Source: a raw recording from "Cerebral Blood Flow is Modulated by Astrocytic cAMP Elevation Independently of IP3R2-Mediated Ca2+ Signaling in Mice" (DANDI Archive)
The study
Astrocytes wrap the brain's blood vessels. The authors ask whether raising astrocyte cAMP changes vessel diameter, and whether this needs calcium release through IP3R2. In test mice, cortical astrocytes express bPAC, a bacterial enzyme that makes cAMP under blue light.

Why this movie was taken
It is one of many recordings and belongs to the control group compared with bPAC mice. The mouse is a female C57BL/6j, 10 weeks old, under ketamine-xylazine anaesthesia. Somatosensory cortex is seen from above with a one-photon macroscope. Left: fluorescence of a red astrocytic calcium indicator, brighter when calcium rises; vessels are dark and single cells are not resolved. Right: smoothed brightness change from the first 14 s, from -20% (black) to +20% (white), mid-grey meaning none. Blue light is on from 14.2 to 15.2 s; an even flash then is light leaking into the camera. The clip is an excerpt (raw frames 255-704 of 1600), 0 to 89.4 s, with three raw frames averaged per frame, about 0.6 s apart. Blood volume, movement and uncorrected bleaching also alter brightness. Scale is not recorded; orientation may be rotated or mirrored.

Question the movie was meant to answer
Without bPAC, does a 1 s blue-light pulse change the astrocyte calcium signal or the vessels, and if so when and where?

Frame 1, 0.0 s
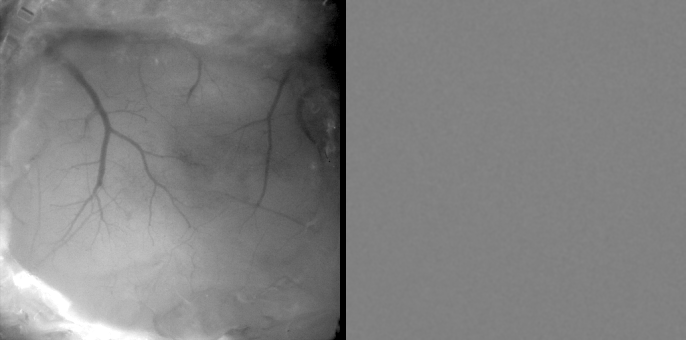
Astrocytes tile this somatosensory cortex, and their endfeet sheathe its vessels, placing them between neurons and blood flow. Known from other work, transmitters such as noradrenaline drive astrocytic calcium release from the endoplasmic reticulum, largely through IP3R2, while other receptors raise cAMP; how these signals set vessel diameter is the study's question. Here the astrocytes carry the red calcium indicator but no bPAC, so blue light has no engineered route to cAMP. The coming pulse therefore tests whether light alone, through heating, native photosensitivity or an effect on the indicator, disturbs astrocytes or vessels.

At this moment the cortex is at rest under ketamine-xylazine, which is known to suppress much astrocytic calcium activity. The indicator glows diffusely from pooled astrocyte somata and fine processes, while surface vessels stand out dark because blood lacks indicator and haemoglobin absorbs light. Two large branching trunks taper into the cortex; they are probably veins, since they run toward a broad dark band at the margin that could be a sinus. The change map is almost uniformly neutral, with no calcium hotspot and no vessel outlined, so astrocyte calcium and blood volume sit near their pre-stimulus averages. Uneven resting brightness reflects expression, illumination and overlying tissue as much as calcium.

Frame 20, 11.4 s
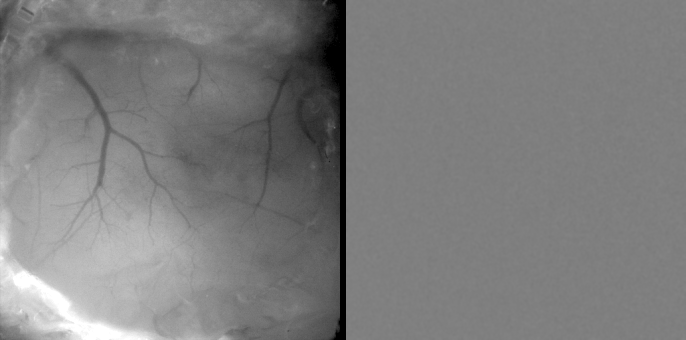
Astrocytes and vessels stay at rest through these 11.4 s before the pulse. The indicator signal shows no local rise or travelling wave, and the trunks and their fine branches keep the same outlines, so neither a pooled calcium event nor a clear change in vessel calibre occurs. Because the map is referenced to these same seconds, it averages to neutral; the informative part is how it moves within them. The cortex dims by roughly 0.4%, while the bright tissue margin barely changes, so a slow drift is already running before any blue light. Indicator bleaching is more likely than falling calcium, since the decline is gradual and fits tissue rich in indicator; it follows no vessel.

This quiet fits the known damping of astrocyte signalling by anaesthesia. It does not show that every cell is silent: brief calcium transients in single processes or endfeet would be averaged away, and small oscillations in arteriole diameter could escape detection at this magnification. Against this small drift, any sizeable response to blue light should be easy to recognise.

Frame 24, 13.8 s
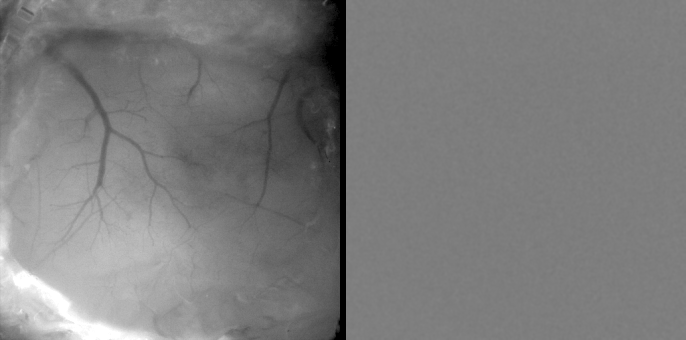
Astrocytes and vessels reach the last moment before the pulse without visible change: the indicator signal shows no local rise or spreading wave, the trunks and fine branches keep their calibre, and the change map stays featureless. No spontaneous event is therefore under way that could later be mistaken for a response to light.

This matters for timing. Astrocytic calcium release through IP3R2 is known to build up over seconds, and blood-volume changes usually follow their trigger by about a second or more, so a response already rising now would overlap the pulse. None is evident at this pooled resolution. A calcium rise or dilation that begins after 14.2 s could then be linked in time to the light, although a single trial cannot exclude a coincidental spontaneous event. The flash itself will hide anything that happens during the pulse, so the seconds just after it will be the first informative ones.

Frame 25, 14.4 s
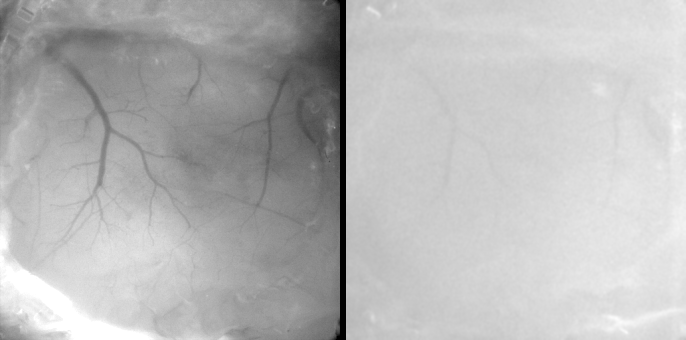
Blue light now reaches the cortex, and the field-wide jump in brightness is mostly light leaking into the camera rather than astrocytes raising calcium. The signal rises within one frame across parenchyma, vessels and tissue margins alike, by about 13% on average. Astrocytic calcium release is known to take longer and to vary between territories, and here no site of origin or spreading front appears. The rise is not fully even: it grades from about 10% on the side of the bright margin to about 16% beyond the smaller trunk. That broad gradient crosses vessels and astrocyte territories, so uneven illumination and resting brightness explain it better than local cell activity.

The large trunks brighten slightly less than the cortex around them, so they emerge faintly on the change map. Haemoglobin absorbs blue light strongly, so blood probably returns less of the leaked light; dilation is not needed to explain this, and the trunks keep their calibre.

Blue light can also directly brighten some red calcium indicators, such as R-GECO1, but not others, such as RCaMP [PMC3586699], so a small contribution of that kind is possible. Any real calcium or vascular response is hard to separate until the pulse ends.

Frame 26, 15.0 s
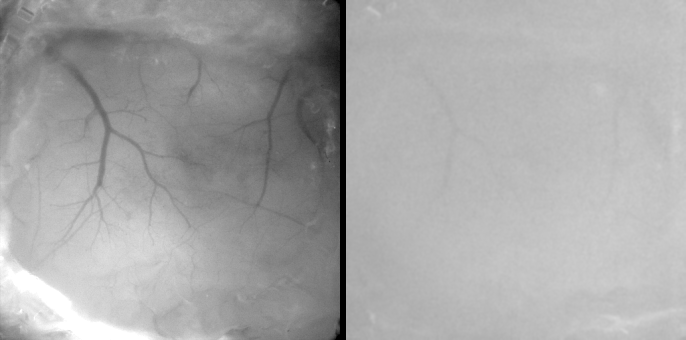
The indicator-rich cortex now loses slightly less of its added brightness than the tissue margins do, so something besides leaked light may be present there. In the margins the rise falls to about two-thirds of its first value, as expected if the light ended partway through this averaged frame. Around the terminal branches of the largest trunk it keeps nearly four-fifths, an excess of about one percent of resting brightness. This excess is broad and strongest where the indicator glows brightest, and it does not match the gradient of the leak.

A light-driven brightening of the indicator itself is probably the simplest explanation: R-GECO1, one red calcium indicator, brightens under blue light and relaxes with a half-life of 0.6 to 0.9 s [PMC3586699]. The indicator used here is not named, and a small, fast, widespread calcium rise would look the same. A typical astrocytic release would be expected to build over seconds from particular territories, and no such origin or front appears.

The small bright patch beside the smaller trunk fades in step with the leak, so it is more likely a scattering spot than a group of active astrocytes. The trunks keep their calibre, though less than a second is too early to judge a vascular response.

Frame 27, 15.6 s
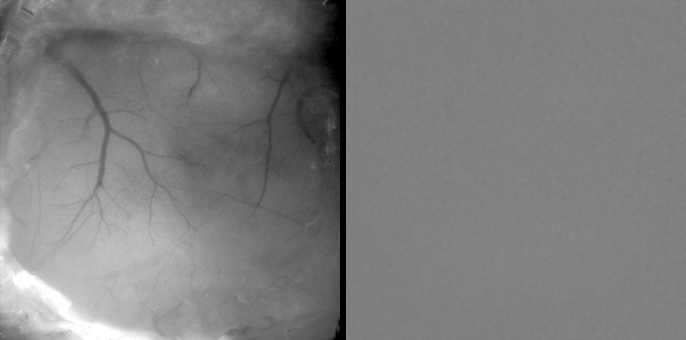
With the pulse over, the leaked light is gone, but the indicator-rich cortex still sits slightly above its pre-pulse trend. The tissue margins are back on their own slow drift, whereas cortex around the terminal branches of the largest trunk stays about 0.8% high, and the patch of cortex between the short vessel and the smaller trunk about 0.6% high. The excess is the same one that lingered as the flash faded, now weaker, so it is too local to be a remnant of the leak. Relaxation of indicator briefly altered by blue light is the likeliest cause; a small, brief calcium rise cannot be excluded from this signal alone. A large astrocytic calcium rise can be, because such calcium is known to take seconds to be pumped back into stores or out of the cell.

The outlines of the trunks and nearly all of the small bright patch have vanished from the map with the leak, which supports absorption by blood and scattering as their sources. The vessels keep their calibre, but it is under half a second since light-off. In mice without any opsin, intense blue light is known to dilate cortical arterioles under this same anaesthesia [PMC5290324], so a delayed vascular response remains possible.

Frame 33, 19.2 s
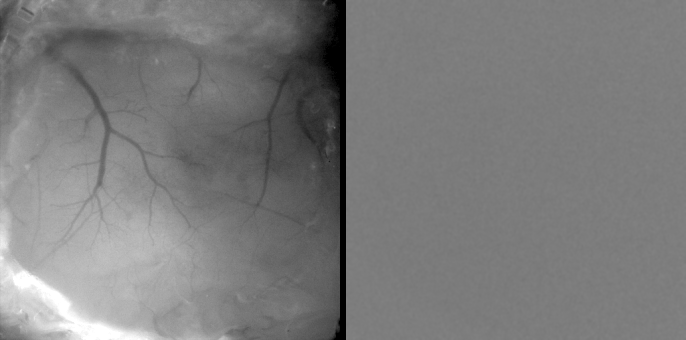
The last trace of the pulse leaves the indicator-rich cortex within a second of light-off, and astrocytes and vessels then stay on their pre-stimulus trend for the next three seconds. By 16.2 s cortex and margins lie together again, a recovery faster than astrocytes usually clear calcium and consistent with an indicator relaxing in the dark. No hotspot or spreading front follows. A single-frame rise of about half a percent at 17.4 s includes the margins, so it is more likely a flicker in illumination than a calcium event.

This window is informative because IP3R2-dependent calcium release, if triggered, would probably have started by now. Light-evoked arteriolar dilation in opsin-free mice also develops within seconds, without an astrocytic calcium rise, and it spares veins [PMC5290324]. Extra blood would absorb more light and darken the map along vessels or across the tissue they supply, yet no such pattern appears and the trunks keep their calibre.

Without bPAC, the pulse therefore recruited neither system strongly. If the trunks are veins, however, their steadiness says little about small arterioles, and slower responses remain possible.

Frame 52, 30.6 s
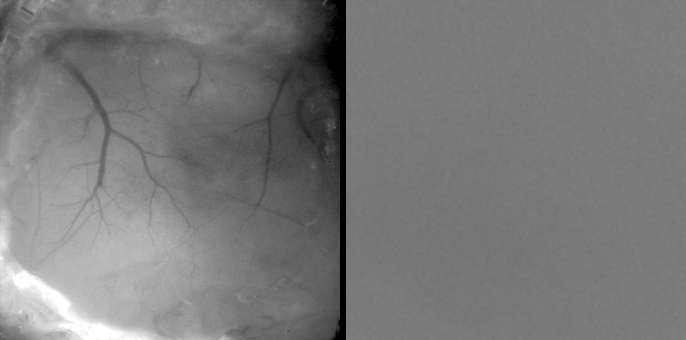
Astrocytes and vessels still show no distinct response by 15 s after the pulse. No territory brightens and no front spreads, so the window in which a delayed, pooled astrocytic calcium rise might have followed the light passes quietly. The trunks keep their calibre to within about one percent.

The tissue signal ends dimmer, by about 1% across the cortex and up to 1.5% around the terminal branches of the largest trunk. The drift continues the one seen before the pulse, at a similar or slightly faster pace. The bright margin also dims, by nearly 1%, so part of the decline is shared by the whole field and probably reflects illumination. The rest is greatest in indicator-rich cortex, and slow bleaching is the simplest explanation. A small, diffuse rise in blood volume or a slight fall in resting calcium cannot be excluded from this single signal. Because the dimming began before the pulse, has no clear onset at it and outlines no vessel, it is weak evidence for a light-evoked effect.

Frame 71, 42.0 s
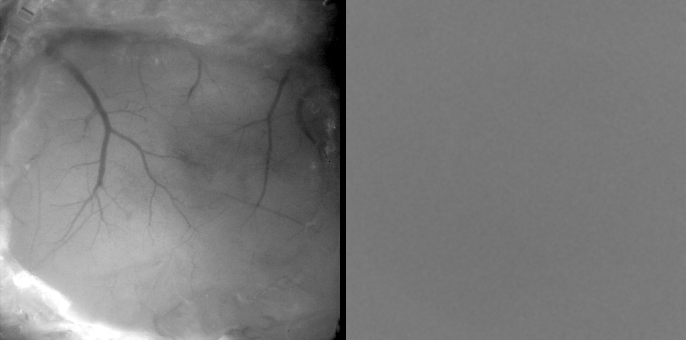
Astrocytes and vessels stay near baseline up to 27 s after light-off: no territory brightens, and the trunks and their branches keep their calibre. The largest trunk has dimmed slightly less than the tissue beside it, by less than a tenth of a percent, too little to show on the map from moment to moment.

This later window matters for the comparison with bPAC mice. In other work, bPAC keeps making cAMP for some seconds after blue light ends, and the cAMP then takes time to be broken down, so effects could outlast the pulse. Without the enzyme, these astrocytes show no slow calcium rise or fall distinct from the drift.

The signal recovers slightly just after 30 s, then eases down again to roughly 1.3% below baseline in the cortex, more around the terminal branches and about 1% in the margins. Bleaching alone cannot produce that recovery. Because the margins recover together with the cortex, a fluctuation in illumination is more likely than a change in blood volume. Nothing here is tied to the pulse, though small diffuse changes in blood volume or calcium remain unresolved.

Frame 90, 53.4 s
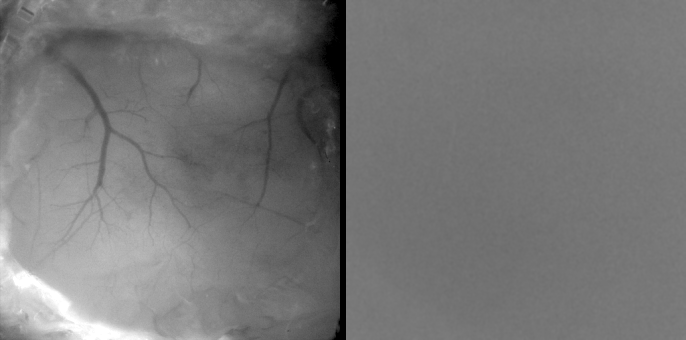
Astrocytes and vessels remain near baseline as far as 38 s after light-off. No astrocyte territory brightens and no front spreads, so this view gives no sign of late, pooled calcium release.

A faint bright outline of the largest trunk is now building on the change map, because blood in the trunk has dimmed about a tenth of a percent less than the cortex beside it. It stands out from the noise near 44 s and again at the end, but it persists between those moments. The trunk's width is unchanged to within about one percent and the tissue hardly moves, so neither sustained constriction nor a sideways shift explains it well. Vessels contain no indicator, so they have less to bleach, which would leave this outline; slightly less blood or a change in its oxygenation is a weaker possibility.

The cortex is about 2% dim, 2.5% around the terminal branches of the largest trunk and 1.3 to 1.4% in the margins. Bleaching would produce that pattern if the cortex holds more indicator, although a small rise in blood volume or fall in resting calcium would also fit. With no onset tied to the pulse, the dimming remains weak evidence for a light effect.

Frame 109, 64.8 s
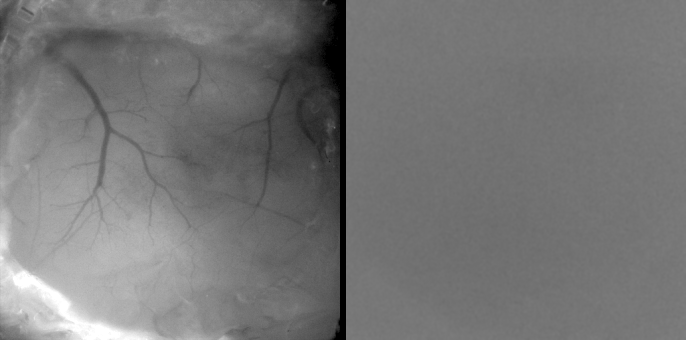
Astrocytes and vessels stay near baseline to almost 50 s after light-off, with no calcium hotspot or spreading front and no visible change in trunk calibre. The faint bright outline of the largest trunk persists, though it is hard to see in single moments, and a weaker one is appearing along the smaller trunk. This favours a slow difference between blood and indicator-bearing cortex, such as bleaching, over brief movements or vessel contractions. One short stretch of the smaller trunk's flank has become clearer, by about 0.7%; that could be a slight local narrowing or shift of the vessel edge, and this view cannot tell which.

The cortex is about 2% dim, rising to 2.7% around the terminal branches of the largest trunk, while the bright margin is down about 1.4%. A second region of extra dimming lies between the short vessel and the smaller trunk. It is a patch where resting indicator brightness is also high, so faster bleaching of more indicator is likelier than local blood pooling or falling astrocyte calcium. So late after the pulse, this control still shows no convincing light-evoked response.

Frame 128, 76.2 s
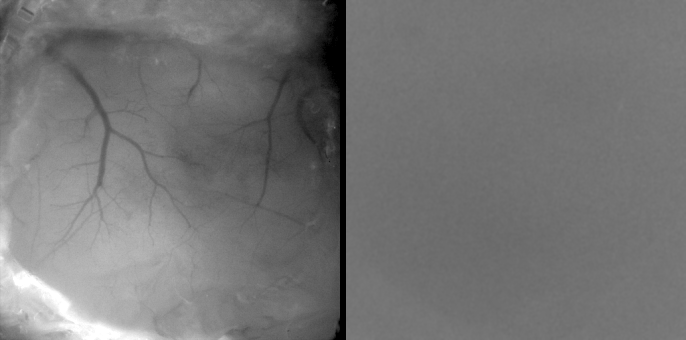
Astrocytes and vessels stay near baseline to about 61 s after light-off. No astrocyte territory brightens and no front spreads. The trunks keep their calibre, while the largest trunk's faint bright outline strengthens to nearly 0.2% and the smaller trunk's remains at about 0.1%, as both lag behind the dimming of the cortex.

The cortex is about 2.4% dim. The dimming is deepest, at about 3%, around and beyond the terminal branches of the largest trunk, while the adjacent bright margin is down only 1.7%. It deepens near 74 s and partly recovers within two seconds. Both margins dip and recover at the same time, so a fluctuation in illumination is more likely than a change in blood volume, though the dip is largest in the terminal cortex. Bleaching would be stronger where cortex is well lit and rich in indicator; the margin's light probably comes more from scatter or autofluorescence. A gradual fall in resting astrocyte calcium remains possible.

The dimmer patch between the short vessel and the smaller trunk persists without a step or a spread, as expected of slow drift rather than a local response. Nothing here ties the drift to the pulse.

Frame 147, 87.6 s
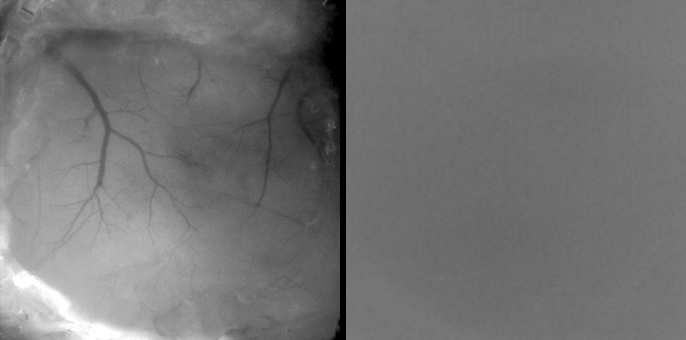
Astrocytes and vessels stay near baseline to about 72 s after light-off: no calcium hotspot or front appears, and the trunks keep their calibre to within about one percent. The bright outline of the largest trunk peaks near 82 s at about 0.25% and then eases back without disappearing. Its long build-up fits blood-filled vessels bleaching less than indicator-bearing cortex; the brief strengthening could be a small change in blood content or focus and does not require constriction.

The cortex is 2.5 to 3% dim, about 3.5% around the terminal branches of the largest trunk, while the bright margin stays nearer 2%. The patch between the short vessel and the smaller trunk remains slightly dimmer than its neighbours. Across the cortex, the tissue that was brightest at rest has dimmed most, as expected if bleaching follows the amount of indicator. A little extra blood or slightly lower resting calcium could still add to it.

Without bPAC, then, this trial shows no convincing calcium or vascular response lasting beyond the first second after the pulse. It cannot exclude single-cell signals, small arteriolar changes or slow effects hidden in the drift.

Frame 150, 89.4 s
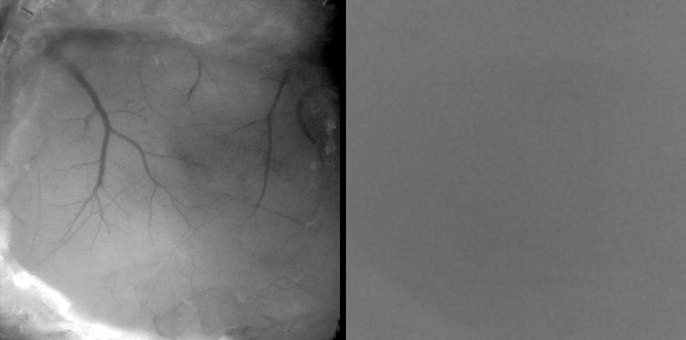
Astrocytes and vessels end the excerpt, about 74 s after light-off, without visible change over these last two seconds. No astrocyte territory brightens, the trunks and their branches keep their calibre, and the cortex stays about 3% dim with only frame-to-frame flicker. The bright margin is still closer to baseline at about 2%, and the extra dimming between the short vessel and the smaller trunk persists, so both belong to the slow drift rather than to a new event.

For the question asked, two changes were locked to the pulse: the leaked light, and a much smaller excess in indicator-rich cortex that outlasted it by less than a second. The excess is probably blue light acting on the indicator, though a small, brief calcium rise is not excluded. Without bPAC, this trial gives no evidence that a 1 s blue pulse alone drives a large or lasting calcium or vascular response. The drift ran at about the same rate before and after the pulse and is probably mostly bleaching; it could still hide a small, slow fall in calcium or rise in blood volume, and one recording cannot speak for the whole control group.

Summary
Astrocytes wrap cortical vessels, and their calcium and cAMP signals may help set vessel diameter. These astrocytes carry a calcium indicator but no bPAC, so blue light has no engineered route to cAMP. From 0 to 13.8 s the anaesthetised cortex was quiet: the trunks, probably veins, kept their calibre, and pooled astrocyte signal only drifted down slowly. At 14.4 s brightness jumped by 10 to 16% across cortex, vessels and margins, as leaked light would do. At 15.0 and 15.6 s a small excess, about one percent or less, remained in indicator-rich cortex after the margins had followed the leak down; it was gone by 16.2 s. This is probably blue light briefly brightening the indicator, since it clears faster than astrocytic calcium usually does. No calcium hotspot or wave, and no visible calibre change, followed up to 89.4 s. The cortex dimmed by about 1% by 30.6 s and about 3% by the end, with up to 3.6% around the terminal branches of the largest trunk and 2% in the bright margin. The dimming began before the pulse and was deepest where indicator was brightest, so bleaching is probably the main cause. Most of the flicker on top was shared with the margins and probably came from illumination.

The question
This movie answers the question partly. Without bPAC, the 1 s pulse caused no large or lasting calcium change and no visible change in the trunks. The frame at 14.4 s shows the leaked light, 15.0 and 15.6 s the small excess in indicator-rich cortex, and 19.2 to 42.0 s no delayed response. Later frames, to 89.4 s, show slow dimming that continues the drift seen before the pulse. Two other control mice given the same pulse show the same brief excess and a similar drift. A bPAC mouse given a 3 s pulse was still about 12% above baseline 14 s after light-off, so a large response would be seen in this kind of recording. A small or slow fall in calcium, or rise in blood volume, could hide in the drift. Events during the flash, single-cell calcium and small arteriolar changes are unresolved. The arterioles matter most, because blue light alone can dilate them while sparing veins [PMC5290324].

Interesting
1. Indicator-rich cortex stays slightly bright as the leak fades (15.0 and 15.6 s). Some red indicators brighten under blue light and relax within about a second [PMC3586699]; a small, fast calcium rise is the alternative. I am fairly sure of the excess, moderately of its cause. A calcium-insensitive mutant of the indicator, or calcium chelation, under the same pulse would separate them.

2. The largest trunk gains a faint bright outline from about 30 s, strongest near 82 s, with a weaker one on the smaller trunk. Width stays constant, so vessels probably just bleach less than the cortex around them. One short flank of the smaller trunk brightens more, by about 0.7% from about 54 s, which could be slight local narrowing. Confidence is moderate for the outline, low for the flank. Recording without blue light, with two-photon diameter measurements in labelled plasma, would test both.

3. No spontaneous, pooled astrocyte calcium event appears in 89 s outside the flash. This fits suppression by anaesthesia, which might also mute a light response. I am fairly sure about large events only. Recording the same mouse awake, with cellular resolution, would show whether anaesthesia explains the quiet.

